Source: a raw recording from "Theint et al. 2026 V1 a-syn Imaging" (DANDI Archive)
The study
Thy1-jRGECO1a mice were injected in primary visual cortex (V1) with alpha-synuclein pre-formed fibrils, which seed aggregates like those in Lewy body dementias, or with a control solution, then imaged awake through a cranial window over the following months.

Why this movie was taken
It is one of many recordings collected to compare spontaneous and visually evoked activity; nobody chose it for what it shows, and it may be uneventful. Mouse 641, awake and head-fixed, upper layers of V1, 1 month after injection; the file does not say fibrils or control. Left: jRGECO1a fluorescence, brighter when neurons and their processes fire; it does not report aggregates. Right: same field, dF/F against each pixel's 30th percentile, 0% (black) to +98% (white); faint flickering grain is photon noise. By protocol, gratings in one of 8 directions were shown to the opposite eye for 1 s, with 3 s gray between; onset times and directions are not in the file. Clip 0-59.6 s, 150 frames, 0.4 s apart, each averaging 4 raw frames (10 Hz); pixels 1.1 µm. Frames were rigidly aligned (largest shift 15 raw px) and smoothed; motion in depth remains, bleaching is uncorrected.

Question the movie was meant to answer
How does cortical alpha-synuclein pathology affect V1 activity during visual stimulation? Here: which cells or regions change brightness, when, and is any change shared or due to movement?

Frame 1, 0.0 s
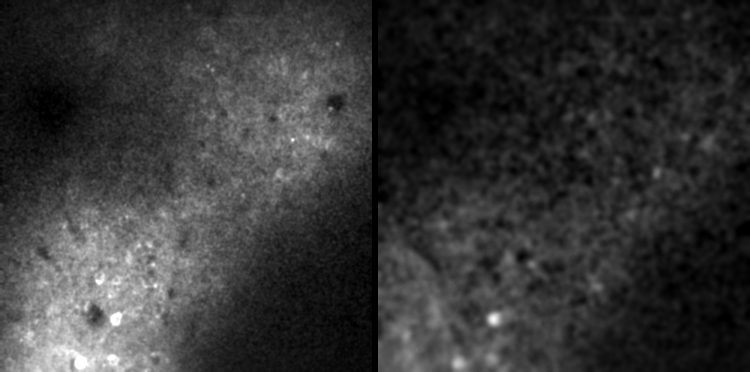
This is a sheet of neurons in the upper layers of mouse V1. Thy1 drives jRGECO1a in a subset of excitatory cells, and their somata sit in a felt of dendrites and axons, the neuropil. Spikes open voltage-gated calcium channels, calcium binds the sensor, and fluorescence rises within tens of milliseconds; in Thy1-jRGECO1a lines it halves in about 110–180 ms once a grating response ends (PMC6181368), so each 0.4 s frame summarises a burst rather than single spikes. In V1 generally, a grating drives the cells tuned to its direction, while arousal and locomotion shift the whole population. Alpha-synuclein fibrils could disturb either, but neither treatment nor aggregates can be read from this image.

At the start, a few cells are active above a raised neuropil. One compact soma among the labelled cells stands well above its own baseline, with two weaker ones nearby, so these cells have probably just fired. The surrounding neuropil is about 28% up, most clearly in a patch with a curved edge; the broad rise could be shared synaptic input, but such a sharp border suggests a vessel edge or a small shift in depth. Small dark holes are probably vessels or unlabelled somata. The large dim flanks give little signal, perhaps under surface vessels or outside the labelled depth, so they say little about local activity.

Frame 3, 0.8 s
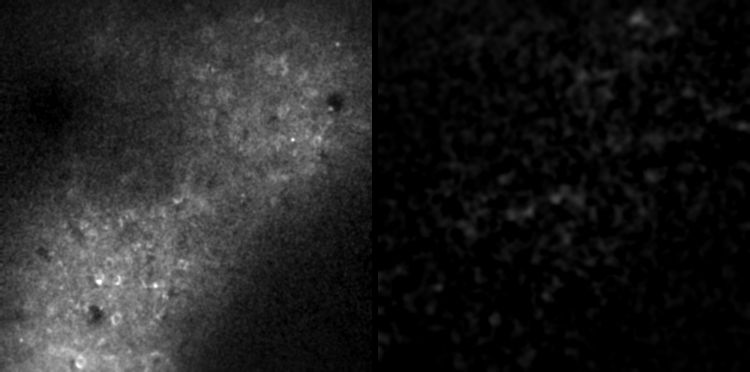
The neurons and neuropil fall silent together here, ending the activation in which the clip began. The bright soma holds its signal through 0.4 s and loses nearly all of it by 0.8 s, along with its weaker neighbours, while the main patch's neuropil goes from about 28% above baseline to 22% and then to baseline. So quick a fall is what this line's sensor allows: in Thy1-jRGECO1a mice the signal halves in 110–180 ms after a grating response (PMC6181368), so one 0.4 s step can clear most of it once spiking and shared input stop.

A change of depth is not needed. The familiar pair of ring-shaped somata, with cytosolic sensor around a dark nucleus, and the finer structure of both patches look alike before and after the fall, and the two brightest somata become rings at the same places as their calcium clears; at their peak they had exceeded the display range, which hid the nucleus. The sharp curved edge in the neuropil was already gone by 0.4 s and remains unexplained.

Whether visual input or arousal held up the shared signal cannot be told from one event. No cell now stands out as strongly active.

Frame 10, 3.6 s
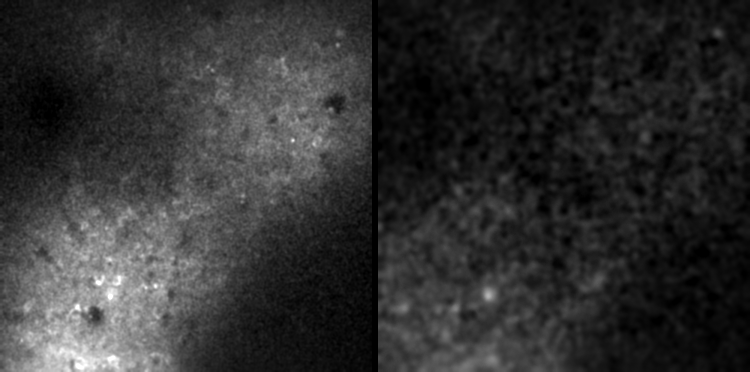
A small group of neurons in one patch of V1 fires here, in a staggered rather than synchronous way. The field stays near baseline through 1.6 s. By 2.4 s a soma beside a dark, vessel-like hole is strongly bright, with a short extension that may be its proximal dendrite, and it stays bright through 3.2 s; it lies across the hole from the cell that was bright at the start, so a different neuron is active. A nearby ring-shaped soma brightens mainly at 2.8 s, while another farther out peaks at 3.2 s. Such different time courses among neighbours favour calcium influx from spiking over movement.

At 3.6 s most of these somata fade together, a different soma stands out, and the patch's neuropil is diffusely raised, to about 20% above baseline. The plane looks unchanged, so shared synaptic input to many dendrites is the likelier source. Neuropil pools many cells' processes, and in other V1 recordings it answers gratings more reliably than single somata do (PMC5519560). This rise comes almost 4 s after the one that opened the clip, as a stimulus cycle would predict, but without onset times it could equally be spontaneous.

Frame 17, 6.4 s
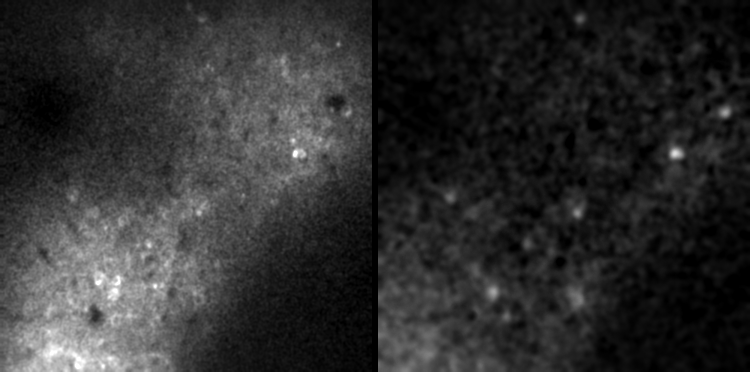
V1's shared rise ends, and activity passes to other small sets of neurons. The neuropil of the main patch, raised at 3.6 s, stays about 22% above baseline through 4.4 s and is down to a few per cent by 4.8 s, a plateau of about 1 s that would suit a 1 s grating. The soma beside the dark hole fades by 4.0 s while cells near the edge of the same patch brighten, strongest at 4.4 s. The patch's main rings remain in view as the signal falls, which favours a real loss of spiking and shared input over movement.

A different group then appears: one distant soma at 4.8 s, others at 5.6 s, then a much brighter distant soma at 6.0 s that is dimmer but still strong at 6.4 s. At 6.0 s one of the familiar ring pair and a filled soma between the pair and the hole also brighten; the soma active at 2.4 s does not. These staggered peaks fit separate cells firing. However, the tissue moves slightly around 5.2–6.0 s and several scattered rings emerge by 6.4 s, so the filled soma may have entered the plane. The plateau centred near 4 s follows the activation at 0.0 s at the stimulus spacing, but one repeat cannot establish it.

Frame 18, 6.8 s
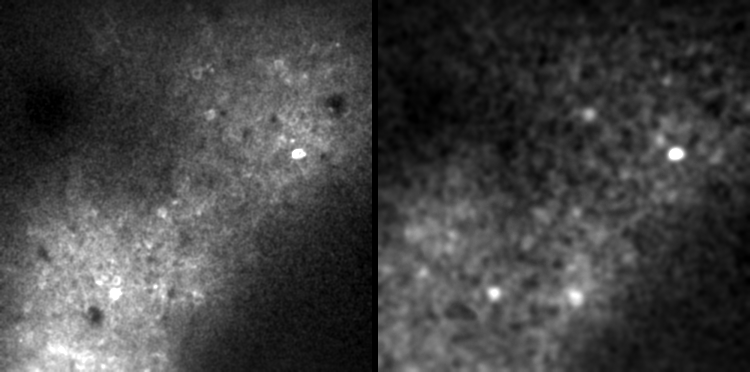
V1 moves from scattered activity to a stronger, partly shared event. Three somata now rise well above baseline: the distant cell, which had dimmed at 6.4 s and has rebrightened, the filled one between the ring pair and the dark hole, and one at the patch's edge. All three were already raised at 6.4 s; the distant cell's dip and return suggest separate bursts of spikes rather than a steady build-up.

The neuropil also brightens broadly within one frame, from about 20% to 36% above baseline in the main patch and more weakly around the distant cell. Dendrites and axons driven together by visual input or arousal could do this. The dark hole stays dark, as expected of a vessel lumen without sensor.

Movement probably contributes too: several weaker somata from 6.4 s fade while different rings appear far from the patch, suggesting a new depth. A shift alone less readily explains the distant cell and the edge cell, large and cell-confined rises; the filled soma is less secure. The event begins over a second before a 4 s cycle would call for it, so running or arousal is at least as plausible as a grating.

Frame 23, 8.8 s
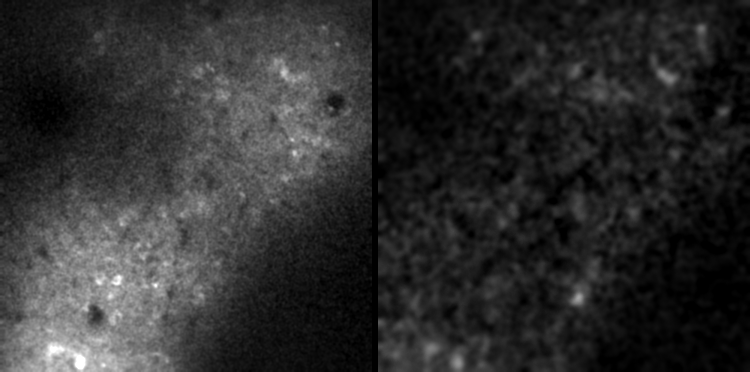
The V1 patch sustains its shared activation for well over a second, then settles back. The main patch's neuropil, which carries many cells' dendrites and axons, stays more than 30% above baseline through 8.4 s and falls to about 13% at 8.8 s, while the distant patch declines earlier. That is longer than the plateau near 4 s, and the tissue shifts by about a micrometre near 7.2 s, so a movement-linked arousal change may be added to a grating response expected around 8 s.

Within this shared rise, individual somata follow different courses. The distant cell stays strongly bright through 8.0 s, probably from repeated spiking, then drops sharply. The filled soma between the ring pair and the hole fades by 7.6 s, as one at the patch's far margin appears and lasts through 8.0 s. At 8.4 s the soma beside the hole that was bright at 0.0 s fires again, with a very bright soma deep in the patch.

Such turnover fits separate neurons firing, but depth shifts probably add to it: different rings come into view at 8.0 s, and weak cells emerge in the distant region at 8.8 s. The plane is back near its usual depth by then, so the final fall is probably mostly lost input.

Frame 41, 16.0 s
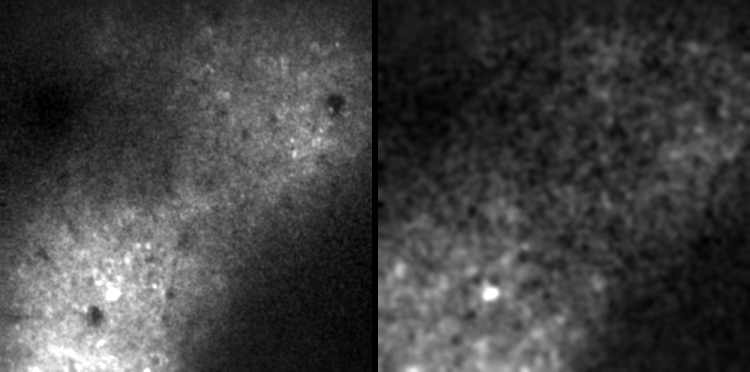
Most of this V1 population alternates between lows and shared rises here. The main patch's neuropil is near baseline by 10.0 s while the distant patch stays faintly raised. Both are quiet at 11.2 and 13.6 s, yet the same ring-shaped somata remain in view. Similar depth at those moments makes reduced spiking and synaptic input a better explanation than lost focus.

Between these lows, at 11.6–12.4 s, neuropil rises again by about 15% and the soma beside the main patch's dark hole fires strongly for all three frames, its ring outline preserved, so calcium influx is likely. The same cell was bright at 0.0 and 8.4 s, each time with raised neuropil, as a grating-driven neuron could be. At 14.8 s the field rises weakly. By 16.0 s the main patch's neuropil is broadly bright, about 40% above baseline, and another soma near the hole exceeds it. Shared visual or arousal input could drive this, but one of the familiar rings has faded while a filled cell appears beside it, so a depth shift probably inflates it.

Activations near 0, 4, 8, 12 and 16 s now fit the 4 s stimulus cycle well, and the quiet at 11.2 and 13.6 s falls between them.

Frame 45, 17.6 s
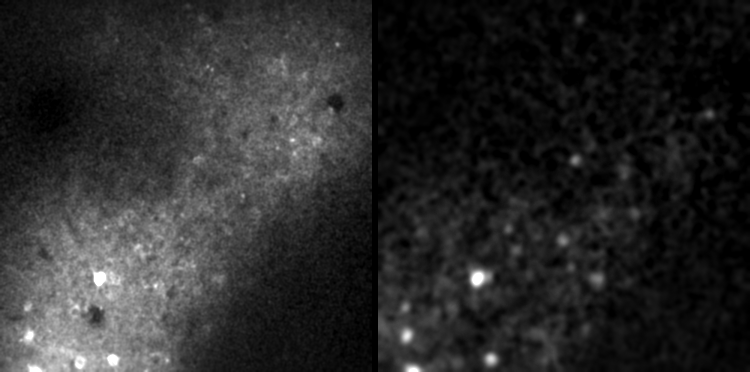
The patch's shared activation drains away while individual neurons keep firing or start to fire. The neuropil is still high at 16.4 s, then falls stepwise to about 15% above baseline at 17.6 s. A decline over more than a second is slower than the sensor clears, so common synaptic input or arousal probably waned gradually.

The soma bright at 16.0 s loses about a third of its signal by 16.4 s and keeps fading. A member of the familiar ring pair, already half again above its baseline at 16.8 s, becomes very bright at 17.2 s with a short pointed extension, probably its proximal dendrite, and stays bright at 17.6 s. Its rise against falling neuropil favours its own burst of spikes over shared background. A cell at the patch's far margin peaks around 16.8–17.2 s and fades, while two near the opposite edge appear at 17.2 s and only one remains strong.

Movement probably adds to this turnover: the tissue slides sideways by about 2 µm at 16.8 s, when the dark hole's border shifts relative to baseline, and several small, weak spots emerge far apart at 17.6 s. Because the rise at 16.0 s came first, the movement cannot be its sole trigger. Whether a grating drove any of these cells remains unknown.

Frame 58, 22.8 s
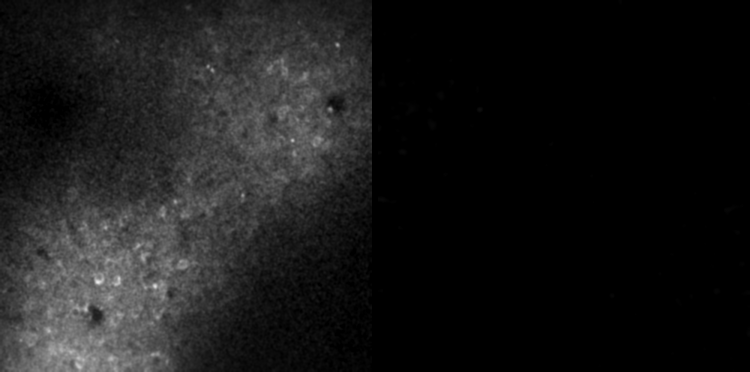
The V1 patch falls quiet, rejoins a shared activation around 20.0 s, then drops below its usual baseline. By 18.4 s the soma that was brightest at 17.6 s has returned to a ring beside another ring-shaped neuron. It brightens again at 20.0 s in the same place, then is a ring once more at 21.2 s, so repeated bursts of spikes are likelier than a new cell drifting into view.

At 20.0 s cells around the dark hole and one distant soma rise with neuropil about 32% above baseline, consistent with common visual or arousal input; a slight shift of the tissue at 19.6–20.8 s allows for arousal. Coming 4 s after the 16.0 s rise, it extends the series that fits the stimulus cycle. One ring at the patch's edge stands out at 22.0 s, then fades with its outline intact, suggesting calcium clearance.

At 22.8 s both patches lie about 12% below baseline and even the dim flanks are slightly low. The cells are as sharp and as well placed as in other quiet frames, so movement is unlikely. The flanks follow the patches' rises as well, probably because they carry scattered or out-of-focus neuropil light. Reduced neuropil activity is the simplest cause, though blood-volume changes after strong visual responses can also dim fluorescence in V1 (PMC12119086).

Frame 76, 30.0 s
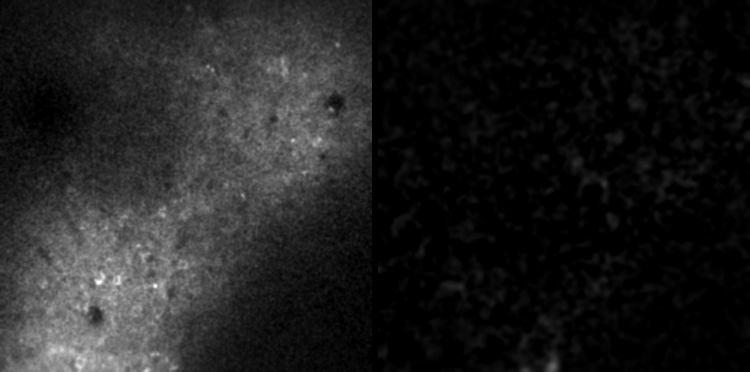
The V1 population recovers from its low and takes part in two weaker shared activations while single neurons fire between them. At 24.0 s the neuropil rises broadly, about 12% in the main patch and less elsewhere, and at 27.6–28.0 s it rises there by a similar amount with no soma clearly dominating at first. Subthreshold input or scattered spiking in fine processes could produce that pattern. With the rises near 16.0 and 20.0 s, this spacing strengthens the 4 s stimulus-cycle idea, and the tissue is steady through both, so they owe nothing to movement. The onsets remain unknown.

At 25.2 s the main patch is low while a ring-shaped soma in the distant patch brightens, so its activity is not simply a field-wide change. At 26.4 s one member of the familiar ring pair and a soma beyond the dark hole brighten; the ring keeps its outline and its partner does not follow, favouring cell-specific calcium influx. A neighbour of the 25.2 s cell brightens at 28.8 s.

By 30.0 s the population is near baseline apart from a soma at the main patch's edge. The small dark gaps and fine bright spots of the distant patch are where they were, so the plane has held still.

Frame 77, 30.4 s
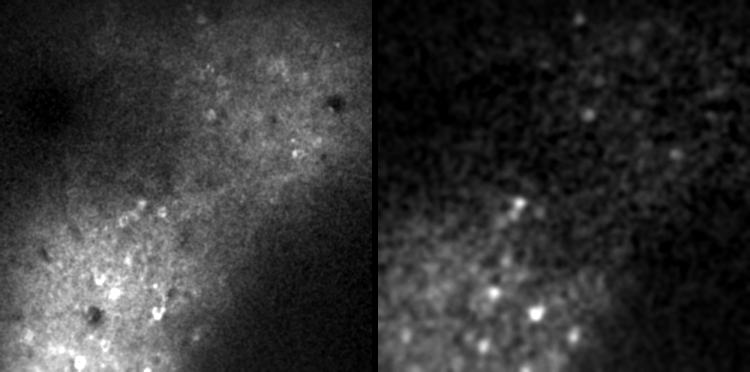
The main patch of V1 goes from near quiet to a strong shared activation within one 0.4 s step. Its neuropil rises broadly, from about baseline to 32% above it, and several somata rise well above that. The strongest are two near the dark hole and one at the patch's inner margin, with weaker cells around them. Rapid common input, visual or arousal-related, could depolarise many dendrites and bring a subset of neurons to spiking. The distant patch's neuropil rises much less, by about 10%, with only a few modestly brighter somata, and the dim flank beside the main patch stays low, so a uniform optical change is unlikely.

Movement probably inflates the event. One member of the familiar ring pair fades as a filled soma appears just beyond it, the same one that appeared at 6.8 and 16.0 s, and new cells emerge in both patches. Some of these "new" neurons may therefore have entered the plane rather than begun firing.

Coming only about 2.4 s after the rise that peaked at 28.0 s, this activation falls off the 4 s beat. One such event does not undo the series before it; it more plausibly marks a spontaneous or movement-linked activation laid over the visual one.

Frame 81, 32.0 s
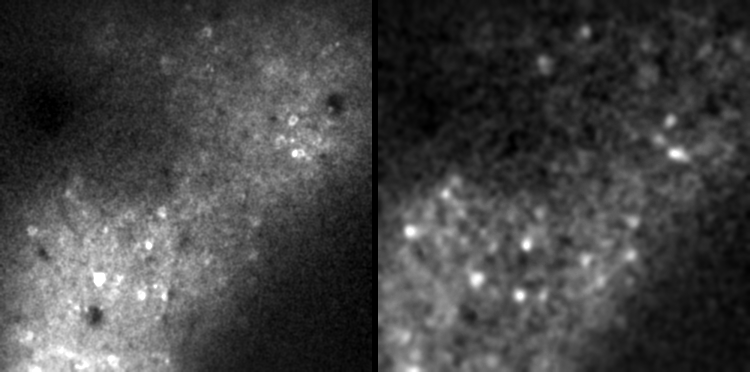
The V1 population runs from one shared activation straight into a broader one while the tissue moves. At 30.8 s the neuropil has fallen only part of the way, and by 31.2 s it is climbing again. At 31.2 s dark and bright borders appear side by side at the main patch's vessel-like hole, and fine detail smears across both patches: the tissue is displaced sideways by several micrometres, the largest movement so far, probably as the mouse moves.

One member of the familiar ring pair, already rising at 30.4 and 30.8 s, becomes intensely bright at 31.2 s and stays so through 32.0 s. So large, confined and lasting a rise suggests repeated spiking, though a depth shift could add to it. Neuropil climbs through 31.6–32.0 s, nearly 40% above baseline in the main patch, and now reaches the bridge between patches and the distant patch. Locomotion strengthens the visual responses of V1 pyramidal cells in other work (PMC5030095), so running during a grating could explain both movement and recruitment; 32.0 s is also on the 4 s beat.

At 32.0 s, sharp rings cluster in the distant patch and new somata dot the main one, so some cells have probably entered the plane rather than begun firing.

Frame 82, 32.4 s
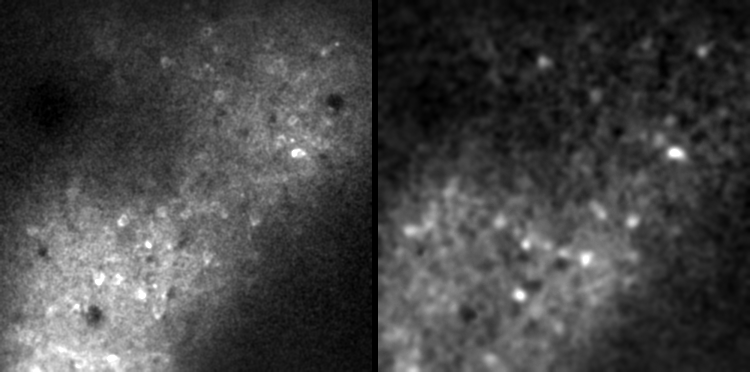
V1's shared activation persists while the bright neurons turn over, partly because the tissue is still moving in depth. The neuropil stays raised across the main patch, close to 40% above baseline and extending toward its inner margin, as expected if common input continues; this sensor would otherwise have cleared much of the signal within a frame.

Within it, the ring-pair member that flared at 31.2 s loses about half its signal and now barely exceeds the neuropil around it, yet both rings remain visible, so a drop in calcium is likelier than simple loss from the plane. A soma near the dark hole stays strongly bright and one at the inner margin brightens, as does a cell in the distant patch whose ring-shaped neighbour dims. These opposite courses favour cell-specific spiking over a uniform optical change.

Other changes are less secure: the outer-margin soma fades as new cells appear, and small dark gaps open beside persistent somata, probably unlabelled cells or vessels newly in the plane. Running or arousal remains plausible, but neither is measured here.

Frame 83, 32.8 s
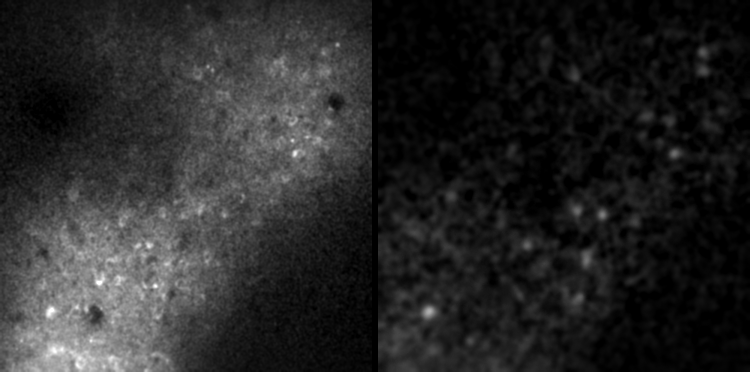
V1's shared activation collapses within one 0.4 s step, leaving a few neurons raised separately. The neuropil falls from about 39% to 12% above baseline in the main patch and lower in the distant one, so common input or arousal drive has probably ended. Calcium clearance can account for so large and synchronous a fall: in Thy1-jRGECO1a mice the signal halves in 110–180 ms (PMC6181368).

The tissue also returns toward its usual depth here, as the familiar rings and fine detail sharpen, so individual cells show a mixture. The distant patch's brightest soma and the inner-margin cell dim in place, as clearance predicts. The bright soma near the dark hole drops almost to the neuropil and can no longer be picked out, as does an elongated cell nearby, while at least one of the familiar rings remains visible. Those two may have left the plane, or may simply be dim cells whose spiking has stopped.

A soma on the outer side of the large dark hole keeps its brightness while the neuropil falls around it, so it now stands out. That favours its own continued spiking, though a small change of focus could help.

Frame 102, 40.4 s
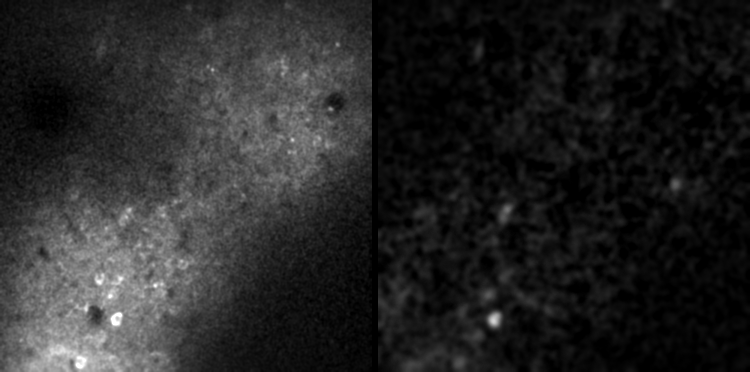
V1 drops into a widespread quiet, then takes part in two modest shared rises, with one neuron firing strongly through the second. By 34.0 s neuropil and somata in both patches are below baseline, lowest near 34.4 s at about −14% in the main patch. The familiar ring pair stays visible and the plane is steady, so reduced spiking and synaptic input probably explain much of this, perhaps as arousal fell after the movement. At 35.6–36.0 s neuropil rises to about 18%, without a dominant cell, and is below baseline again by 36.8 s.

Scattered cells rise modestly at 38.0 s. At 39.6–40.0 s neuropil lifts by about 12%, and the soma right beside the dark hole climbs over three frames to a strong peak at 40.4 s, as the neuropil is already fading. Its dark nucleus shows clearly, and the ring pair beside it stays steady, favouring calcium influx from its own spikes. This is the cell that fired at 0.0, 8.4 and 11.6–12.4 s. The bright ring near the patch's lower margin also flared at 40.0 s and is halfway back by 40.4 s.

Both rises keep the 4 s spacing with no tissue movement, as gratings would, and a cell that answers only some cycles fits direction selectivity.

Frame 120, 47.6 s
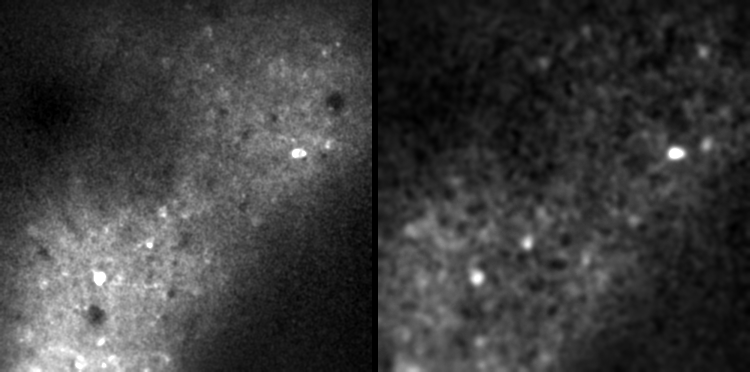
The V1 population alternates between lows and weak, local activity, then enters a strong shared activation. Neuropil sinks at 41.6 s, and by 45.2 s nearly all of both patches lies below baseline. Between these lows, a few distant-patch cells rise weakly at 42.8 s. At 43.6–44.4 s the soma beside the dark hole fires again as neuropil rises by about 12%, 4 s after its last burst.

That soma sinks into the neuropil at 41.6 and 42.8 s, but the ring pair and fine structure stay unchanged and a faint ring persists at its place, so it is probably a dim cell that shows clearly only when calcium enters. Its return with the neuropil on the 4 s beat makes it a good candidate for visual drive.

At 45.6 and 46.4 s fine detail blurs as the tissue moves, neuropil lifts briefly off the beat, and one familiar ring-pair cell brightens from 46.0 s. By 47.6 s it is intense, as are an inner cell and a distant soma, while neuropil rises about 31% in the main patch and more weakly beyond. Movement preceding recruitment recalls 31.2–32.0 s and suits arousal or running, here perhaps boosting a response due near 48 s. The pair's partner fades, so changed depth probably contributes.

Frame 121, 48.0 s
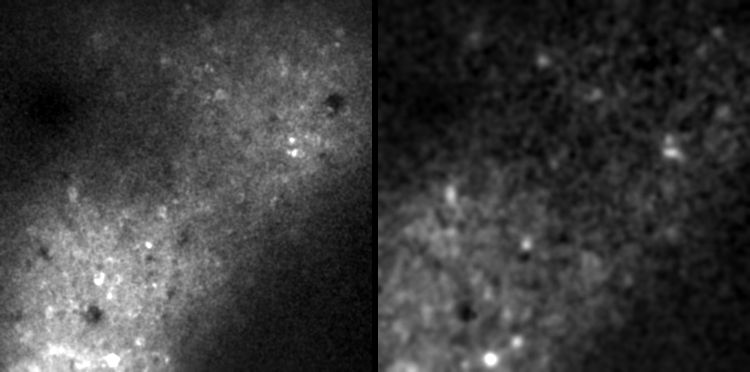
V1's shared activation holds in the main patch while its brightest neurons are exchanged within 0.4 s, probably through a mixture of firing and a change of depth. Neuropil there stays about 33% above baseline, consistent with continuing common input, while the distant patch's neuropil weakens slightly.

The ring-pair cell that was intense loses half its signal and shows a ring again, in the same place. Falling calcium explains this most simply, since at 47.6 s the cell exceeded the display range and its nucleus would have been hidden, so the filled look is not by itself evidence of a new depth. The bright distant soma likewise dims and gives way to two small, separate spots.

Meanwhile a soma at the main patch's lower margin becomes strongly bright, with a weaker neighbour and an elongated cell at the opposite edge. The lower-margin soma was already rising at 47.6 s and has been active in earlier events, so its own spiking is likely. The vessel-like hole stands dark against the raised neuropil, as a lumen without sensor should. Some of the smaller newcomers may still be in focus rather than firing.

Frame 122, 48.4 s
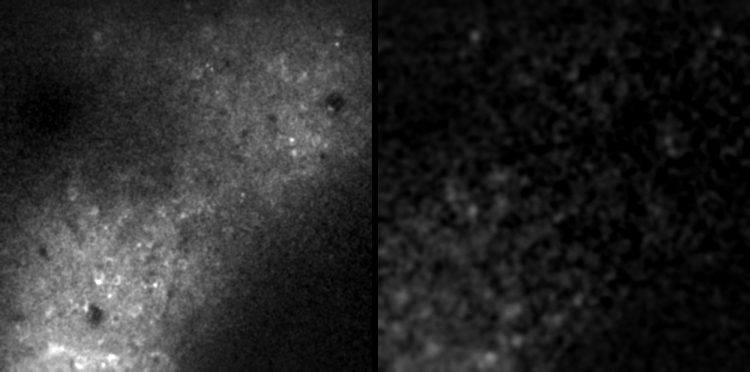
V1's shared activation more than halves within one 0.4 s step, as at 32.8 s, and the tissue returns toward its usual depth at the same time. Neuropil drops from about 33% to 14% above baseline in the main patch and close to baseline in the distant one, with a residue toward the lower margin, so common visual or arousal input has probably waned. Calcium clearance is fast enough to explain the fall; the sensor in these lines would lose more than this in 0.4 s if input had stopped abruptly at 48.0 s. The plane's return shows in the ring-pair partner, which reappears beside its neighbour, and in other rings that sharpen.

The elongated cell at the patch's edge loses nearly all its signal, and the compact inner cell can no longer be picked out. These two may have been brought into focus by the movement, or may be dim cells that have stopped firing. The lower-margin soma and the two distant spots dim but stay visible in place, as calcium clearance predicts. No cell now fires strongly.

